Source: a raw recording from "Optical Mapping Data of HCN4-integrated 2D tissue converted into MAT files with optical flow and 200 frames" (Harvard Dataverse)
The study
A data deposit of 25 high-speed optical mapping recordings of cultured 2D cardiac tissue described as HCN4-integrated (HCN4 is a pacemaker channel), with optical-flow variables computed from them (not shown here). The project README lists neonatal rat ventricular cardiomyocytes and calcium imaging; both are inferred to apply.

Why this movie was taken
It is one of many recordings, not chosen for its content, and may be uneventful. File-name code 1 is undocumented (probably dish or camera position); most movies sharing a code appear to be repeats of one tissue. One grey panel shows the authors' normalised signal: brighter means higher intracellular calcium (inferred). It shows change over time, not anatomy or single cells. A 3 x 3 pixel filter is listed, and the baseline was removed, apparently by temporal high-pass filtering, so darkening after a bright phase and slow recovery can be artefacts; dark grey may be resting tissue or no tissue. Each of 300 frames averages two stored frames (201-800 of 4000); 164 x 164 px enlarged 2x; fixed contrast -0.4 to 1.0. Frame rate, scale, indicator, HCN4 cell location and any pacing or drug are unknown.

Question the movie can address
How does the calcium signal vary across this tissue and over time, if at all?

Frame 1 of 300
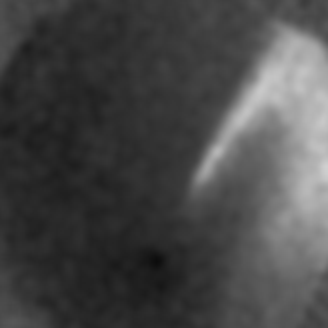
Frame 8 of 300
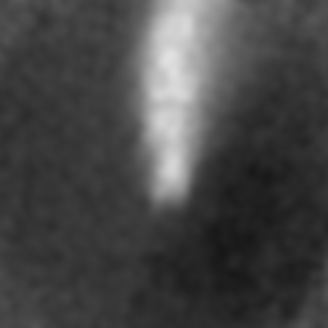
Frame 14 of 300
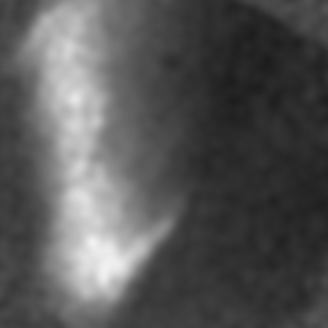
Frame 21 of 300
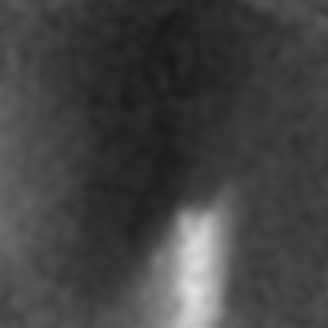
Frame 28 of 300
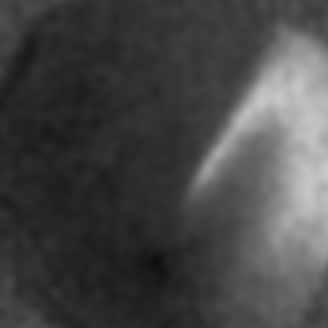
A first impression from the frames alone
A fixed line-like core beside a long quiet interval is an unexpected combination. The arms turn at the same two points along the same oblique axis from frame 14 to frame 300, and most tissue is at low calcium for most of each turn. Established theory links freely rotating line-like cores to refractory tissue close ahead of the tip, usually with a short gap and often with a core axis that shifts between turns. Here the axis does not visibly rotate and the calcium gap looks long. Inference: the tip may be limited by weak excitability, curvature or poor transverse coupling, not by its own refractory tail. One speculative route is HCN4 current depolarising resting cells and inactivating sodium channels. Anisotropy fixing the axis, a thin line of weak coupling, or refractoriness outlasting calcium are simpler alternatives.

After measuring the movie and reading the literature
A rotating calcium wave turns around fixed line
In a sheet of cultured heart cells, a calcium wave circles the same short oblique line every turn; in another recording of apparently the same sheet the line lies elsewhere but points much the same way, along the direction in which the sheet conducts fastest, as expected of ordinary direction-dependent re-entry.

What could not be tested comes first: there is no voltage, premature stimulation, alignment image, HCN4 blocker or HCN4-free sheet, so the cause of block at the wave tip is open. All counts come from one probable tissue.

What is seen: a single rotating calcium wave turns every 27.3 display frames around a short oblique line. In 10 of 10 turns the line keeps its angle (63.8 ± 1.0°) and its centre to about a pixel; the same measurement detects an imposed 2° rotation per turn. The ends are less sharp than the first reader implied: delay across the line fades smoothly, and its length depends on threshold.

The quiet interval is also real in calcium. Cells beside the line are 90% recovered after a third of a turn, or about 0.4 after a rough filter correction. The wave on the far side passes at about half a turn, when their calcium is at 0-2% of its range, and does not excite them.

All three other recordings opened show such a core, at two separate sites in all. In 1221 the line lies about 41 pixels away at 61°, and a wave crosses the former core site with normal amplitude. That argues strongly against a fixed thin defect. Comparing the same places in 1217 and 1221, the wave running nearer to 63° was faster in 90 of 97 blocks; local fits put the fast axis at 67° with a speed ratio near 3. Evidence against: 1210 is less clean (76-84% of blocks), its whole-field fit fails, its core angle falls to 53° at the strictest threshold, and the pooled whole-field fit is about 10° off. On balance the line's direction follows tissue-wide anisotropy.

That makes the combination expected. Theory of line cores with shifting axes concerns uniform tissue; anisotropic re-entry can give a fixed axis and an excitable gap (established knowledge, not checked in an opened source). Steady rotation tests excitability from the side only up to half a turn and again at a full turn. A refractory period of 17.4-27.3 frames, about twice the calcium transient, would explain everything, as would weak transverse drive. Averaging and filtering may blur the line and shorten calcium, but cannot move the core between recordings.

The record mentions no rotors or cores; no paper was found. PMC6004038 already shows fixed thin lines of functional block as re-entry cores that appear elsewhere after restart. What remains is the shared axis at two sites, a new case of a known kind.

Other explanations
(a) Refractoriness outlasting calcium along an anisotropic line, as the block mechanism: about 45%. For: every failure is at 0.52 T or less; the same site conducts across the line in 1221 when a full turn has passed. Against: it must last about twice CaTD90, and in many myocytes the action potential is no longer than the calcium transient (established knowledge, not measured here). 

(b) Weak transverse source-sink drive or curvature with recovered tissue (true excitable gap): about 45%. For: flank calcium 0-2% of range, speed ratio about 3, gradual slow cross-line conduction near the ends. Against: a broad wave crosses the 1217 core site normally in 1221; no voltage or premature stimuli. 

(c) Fixed thin line of weak coupling at this site: about 4%. Contradicted by 1221, provided it is the same tissue (r = 0.81). A low-amplitude patch near row 115, col 80 stays low in 1221 (0.88; 0.63-0.65 in the others) and may help hold the core in 3 of 4 recordings. 

(d) HCN4 depolarisation inactivating sodium channels: about 4%; no pixel evidence and no control; the slow upward drift between beats can be the filter. 

(e) Projection, averaging, filtering or excerpting: about 2%. Pair-averaging and the 3 x 3 filter can blur the block and create intermediate, low-amplitude signals on the line; the high-pass filter can shorten calcium and darken the gap; removal of the baseline hides resting level. They cannot create an oblique core that moves between recordings on the same pixel grid. The excerpt holds about 11 of roughly 73 turns, so stability later is untested. No identical neighbouring frames. 

(a), (b) and (d) are mechanisms within the main explanation, not additional to it.

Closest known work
Nearest opened: PMC6004038 (passages), HL1-6 atrial-line monolayers. Same: re-entry cores imaged with calcium are thin lines of functional block, fixed during a recording, and re-entry never returned to the same site after it was stopped and restarted. Differs: single-cell scale, described as homogeneous layers, no common axis reported in the passages read, interpreted as resembling leading circle. Left as new: only the shared axis at two core sites in one sheet and its match to the fast-conduction axis.

PMC4452796 (opened, passages): stable spontaneous re-entry in neonatal rat monolayers by calcium imaging, uneven speed around the loop, central core about 0.31 mm2; no axis test in passages read. Its reference list names Bursac 2002 (controlled anisotropy) and Bursac and Tung 2006 (functional re-entry in anisotropic cardiac monolayers): titles only, not opened; the latter is likely the nearest system and may already show this. PMC4629901 (abstract only): model block from anisotropy at velocity ratios 2.4-6.2, at borders between differently aligned areas. PMC6195347 and PMC10729946 (opened for keywords): optogenetic control of cores; no match. Dillon-type anisotropic re-entry is recalled, a lead not checked.

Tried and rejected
Fixed structural line (rejected by 1221). Slow axis precession (rejected; imposed 2°/turn detected). Filter-shortened calcium as the whole gap (a rough correction moves CaTD90 only from 0.33 to 0.38-0.40 T in 1217). Absolute core length (threshold-dependent). Whole-field single-ellipse fit (failed in 1210), replaced by the same-place test. Physical speeds and rates: not computable, no frame rate or scale. Searches for the exact combination found no match.

